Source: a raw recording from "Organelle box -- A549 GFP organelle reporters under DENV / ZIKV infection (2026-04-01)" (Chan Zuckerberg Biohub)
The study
Live A549 human lung adenocarcinoma cells, each well carrying one GFP-tagged organelle marker (SEC61B, TOMM20, EEA1 or CLTA), were imaged in 3D on a spinning-disk confocal in uninfected, Dengue-infected and Zika-infected wells, two wells per condition.

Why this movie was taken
It is one field of an uninfected control well (A2), one of 18 uninfected fields with this marker, for comparison with infected wells; it was not chosen for what it shows. Left panel: GFP-tagged SEC61B, a marker for endoplasmic reticulum, as a maximum projection that may not span the whole cell depth, shown with gamma 0.7; the brightest parts can saturate. Right panel: label-free phase of the same field, one plane, reconstructed from brightfield. Scale 0.352 µm per pixel. There are only 4 frames, at 0, 6, 12 and 18 h after the first frame; in the infected wells, filming began a few hours after virus was added. Cells can move, divide or detach unseen between frames. No channel reports infection, the archive's predicted nucleus and membrane channels are not shown, and bleaching, drift and focus were not corrected.

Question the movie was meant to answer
Without virus, what do the SEC61B signal, cell shape and cell number look like over 18 h, and do they change?

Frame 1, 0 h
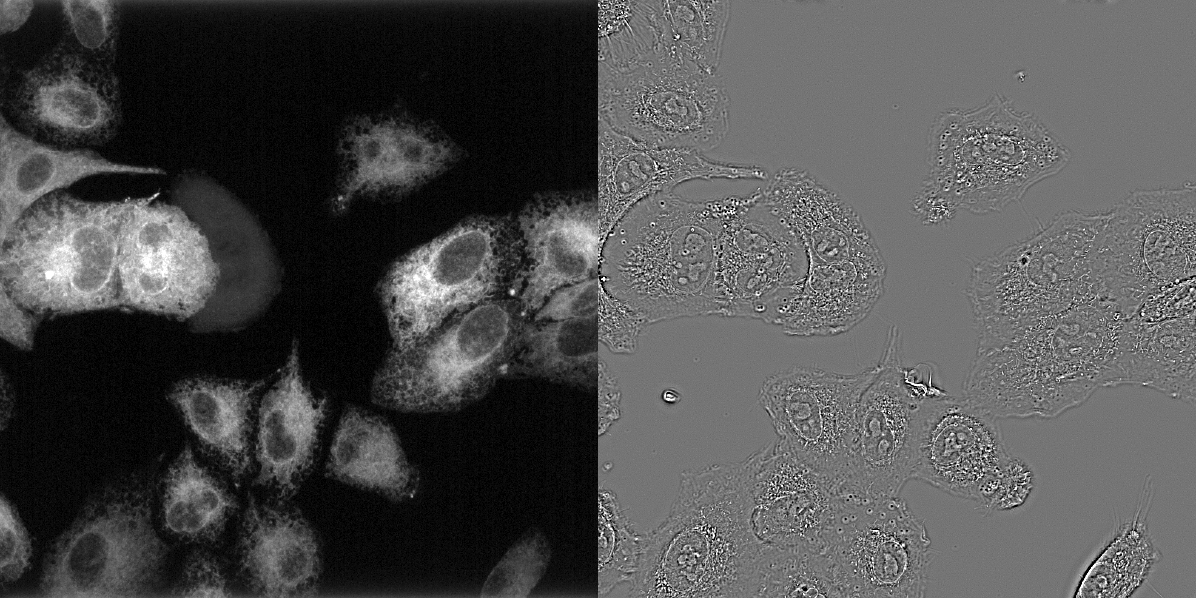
These A549 lung carcinoma cells each run one continuous endoplasmic reticulum, and GFP-SEC61B marks its membrane. SEC61B is the small tail-anchored subunit of the Sec61 channel, through which ribosomes feed secretory and membrane proteins. The ER is continuous with the outer nuclear membrane, so the marker rims the dark nuclei, is densest around them where ER is stacked and the cell is thick, and thins outward into a lace of tubules. Dengue and Zika viruses replicate in invaginations of this membrane (PMC11852961); this uninfected well shows how ER, shape and number vary without them.

At the start nearly all cells are healthy and in interphase: they lie spread in subconfluent islands with free space to grow or crawl into, and phase shows nucleoli and granular cytoplasm. One cell, cut by the corner of the field, is rounded, with compact marker and long radiating fibres, probably a mitotic cell held by its retraction fibres. Marker level differs greatly between neighbours, probably through unequal expression. Beside a very bright pair lies a faint, well-spread area without ER lace, so it probably makes little or no intact tagged protein; phase shows two nuclei in it, so it is one binucleate cell or two closely joined cells. The bright cell touching it shows two nuclear profiles flanking a dense ER patch; in phase they look like lobes of one C-shaped nucleus, so it may not be truly binucleate. Two cells carry granular knobs at one end, possibly retracting tails or blebs.

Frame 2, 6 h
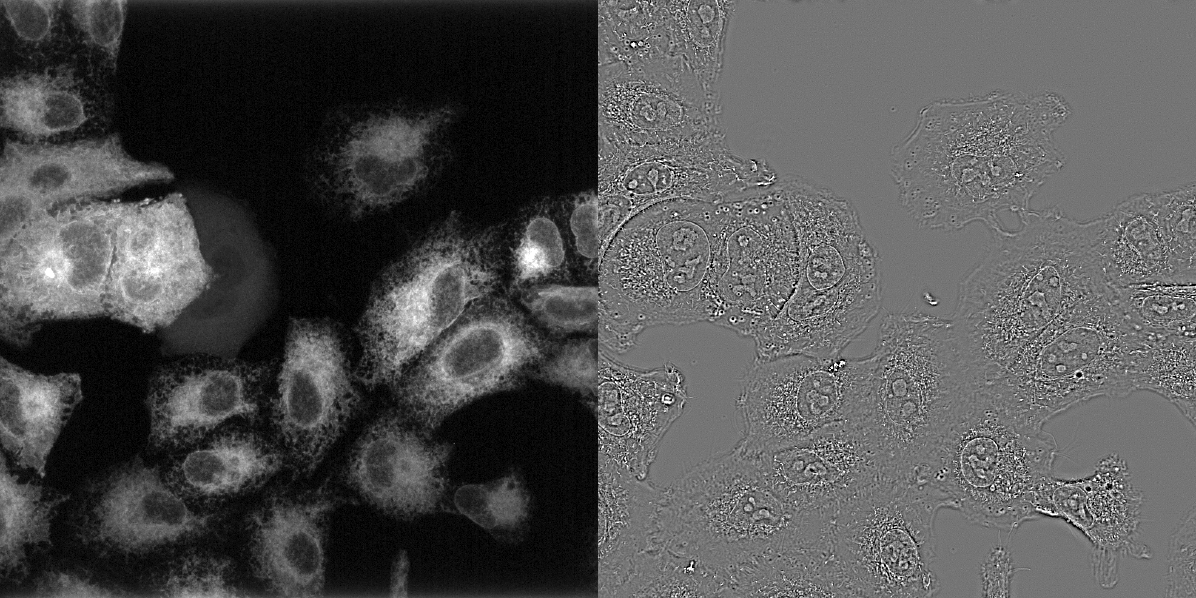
The cells have mostly spread and crawled into free space, and none shows collapsed ER or looks dead. The marker now covers about 60% of the field, up from about half. In the lower group they flatten into broad, touching sheets: phase shows contact with both the faint area and the island opposite, and their open tubule lace now extends into the newly covered ground around a denser perinuclear zone. ER usually follows the spreading edge along microtubules, which probably explains this. The lone cell has widened and lost its knob, though a smaller one sits at its other end, and the second knob is gone too, fitting transient tails or blebs. Near the lower edge, a small cell has apparently crawled up to a neighbour, trailing fibres. Where the corner cell was rounded, a flat cell with a rimmed nucleus and open lace now lies, as expected if it left mitosis and respread.

The bright pair keeps its dense juxtanuclear ER. Phase draws one continuous, kidney-shaped outline around the two nuclear profiles of the right-hand partner, so a single lobed nucleus with ER packed in its notch is now likelier than two nuclei. The faint area still holds two nuclei, dim against a diffuse cytoplasmic signal: trace marker or autofluorescence. In the opposite island, two compact nuclei lie where one large one was clear; division or crawling in are both possible. One of these cells packs its ER into a dense cap beside the nucleus.

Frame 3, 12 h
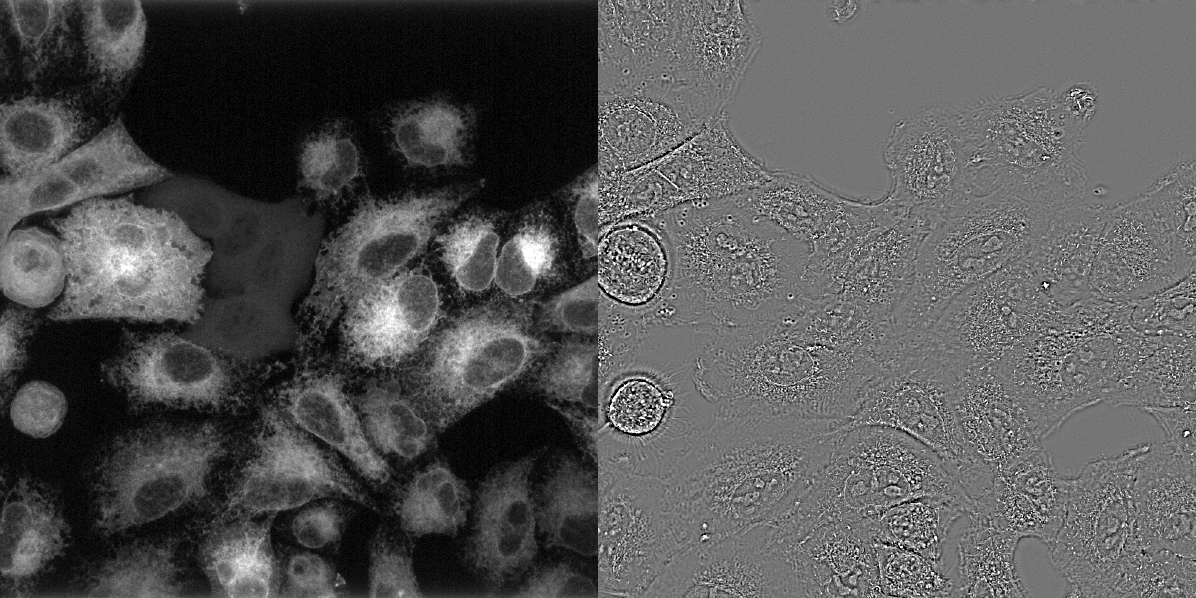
The culture is proliferating and closing its gaps; marker covers about three quarters of the field. Two cells have become spheres about 20 and 27 µm across, with crisp round outlines in phase. The larger lies where the bright pair's left-hand cell was spread, and is probably that cell. The smaller, ringed by fibres like the retraction fibres of a mitotic cell, lies where a flat cell had crawled in at the field's edge. Their ER has drawn in from open lace to concentric layers, and in the larger it surrounds a dark, irregular centre without a nuclear rim. This fits mitosis, when ER turns from tubules to sheets (PMC5021524) and is excluded from the spindle zone (PMC13337110), better than death, although chromosomes are unlabelled. The other bright cell stays flat, keeps its two nuclear profiles and has spread into the space its partner gave up.

Elsewhere, likely daughters have appeared: two smaller cells lie where the lone cell was, and in the opposite island two compact neighbours carry dense, off-centre ER caps where one capped cell was clear, as expected if it divided and shared its ER. The 6 h gap hides the divisions themselves, so arrivals cannot be excluded.

The faint area now contains four nuclear outlines instead of two and bridges the gap, so its nuclei probably all divided and low marker level was inherited, though similar cells may have joined. Flat cells keep reticular ER and clear nuclear rims, with no sustained collapse or clumping.

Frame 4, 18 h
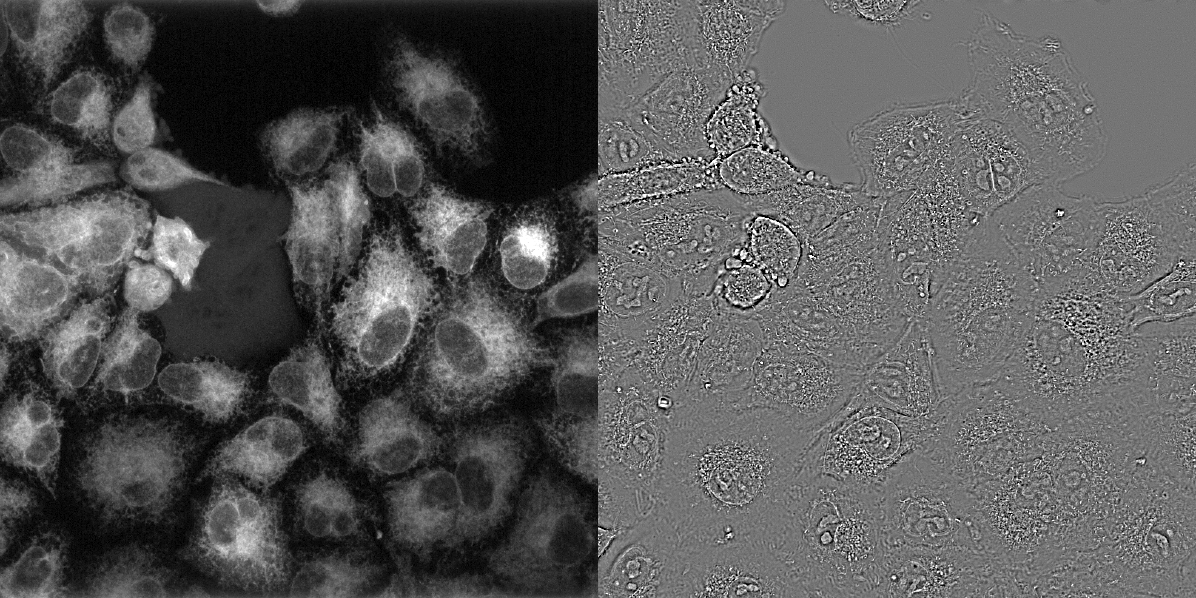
The culture keeps growing and closes most of its lower gaps; marker now covers about 85% of the field. Both spheres are gone. Where the smaller one lay, a neighbouring pair of compact cells has flattened, with nuclear rims and reticular ER. This strengthens the mitotic reading: daughters probably respread and rebuilt their ER lace, although the 6 h gap breaks lineage.

The bright group can no longer be followed cell by cell. Two large flat bright cells now lie where the larger sphere and its neighbour were, one with a broad, lobed nucleus beside dense ER, so it could be the earlier cell with two nuclear profiles. Next to them, against the faint area, sit two compact, bright bodies with small blebs and sharp phase outlines. They may be recent daughters of a bright cell, since blebbing is common as cells exit mitosis, but contraction or early death fits too. Just above, two thick, tapered cells edged with blebs lie where a spindle-shaped cell, or pair, with two nuclei had spread, and are equally ambiguous.

The faint area keeps four nuclei and its low signal. In the opposite island, one capped cell has spread and its ER has opened out, while the other keeps its dense cap, so that arrangement is partly transient. Uninfected cells thus vary widely in ER density and shape, without culture-wide ER collapse.

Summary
The endoplasmic reticulum (ER) folds and translocates proteins and is continuous with the nuclear envelope. GFP-SEC61B shows it as nuclear rims, a dense perinuclear zone and a peripheral lace, all of which change with cell shape.

At 0 h the A549 cells form separate islands, with very unequal marker levels and one rounded cell at the field's corner. By 6 h they have spread and made contacts, their lace reaches into the newly covered area, and a flat cell lies where the rounded one was. At 12 h two cells are spheres with concentric ER, probably in mitosis; likely daughters lie where the lone cell was and in the opposite island, and the faint area holds four nuclei instead of two. By 18 h both spheres are gone, flat cells with reticular ER lie in their place, and most lower gaps have closed while the upper gap stays open. Two compact, blebbing bodies beside the bright cells may be dividing, contracting or dying.

Thus growth, spreading and probably division reshape the ER, and most cells keep or rebuild a reticular network.

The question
The movie answers it partly. Most flat cells keep rimmed nuclei and reticular ER in all four frames, so I see no culture-wide collapse. Individual signal and shape do change: spreading (0 to 6 h), rounding (0 and 12 h), and blebbing or tapering in a few cells (18 h). Cell number in the field rises from roughly 24 to about 45, nuclei counted by eye with edge cells included, and marker cover rises from about 50 to 85%. Division probably contributes, but so can crawling across the field edge. Mean signal inside cells falls by about 13%. It stays level in three other uninfected fields, which argues against general bleaching; the growing share of dimmer cells probably explains it. The bright flat cells at 18 h are also somewhat dimmer than those of 0 h. Six-hour gaps hide division, death and lineage, and one field cannot set the normal range.

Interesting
1. Several cells show paired or deeply lobed nuclei: the bright cell at 0 to 12 h, whose profiles look like lobes of one nucleus in phase at 0 and 6 h, the lone cell at 6 h, and several at 18 h, including two nuclei pressed together along a straight line beneath one shared ER mass. This could mean failed cytokinesis, recent division or overlapping cells. The profiles are fairly sure, the cause is not. Imaging every 5 to 10 minutes with DNA and membrane markers would tell.

2. The faint sheet stays dim for 18 h while its nuclei go from two to four between 6 and 12 h. Low marker level may be inherited, through silencing or lack of the tag; similar cells joining is an alternative. Dimness and nuclear number are clear, inheritance is a guess. Sorting and regrowing dim cells, then genotyping them and measuring tagged mRNA and protein, would test it.

3. One cell in the island carries a dense, off-centre ER cap at 6 h, two neighbours do at 12 h, and one cap remains at 18 h. The cap could be stacked ER gathered near the centrosome, or simply thicker cytoplasm, so I am moderately sure only of the local enrichment. It matters because Zika virus gathers SEC61B-marked ER into a dense crescent in other cells (PMC7708840); here a cap forms without virus, so a cap alone cannot signal infection. Full-depth 3D imaging with centrosome and Golgi markers, electron microscopy, and microtubule depolymerization would separate these.

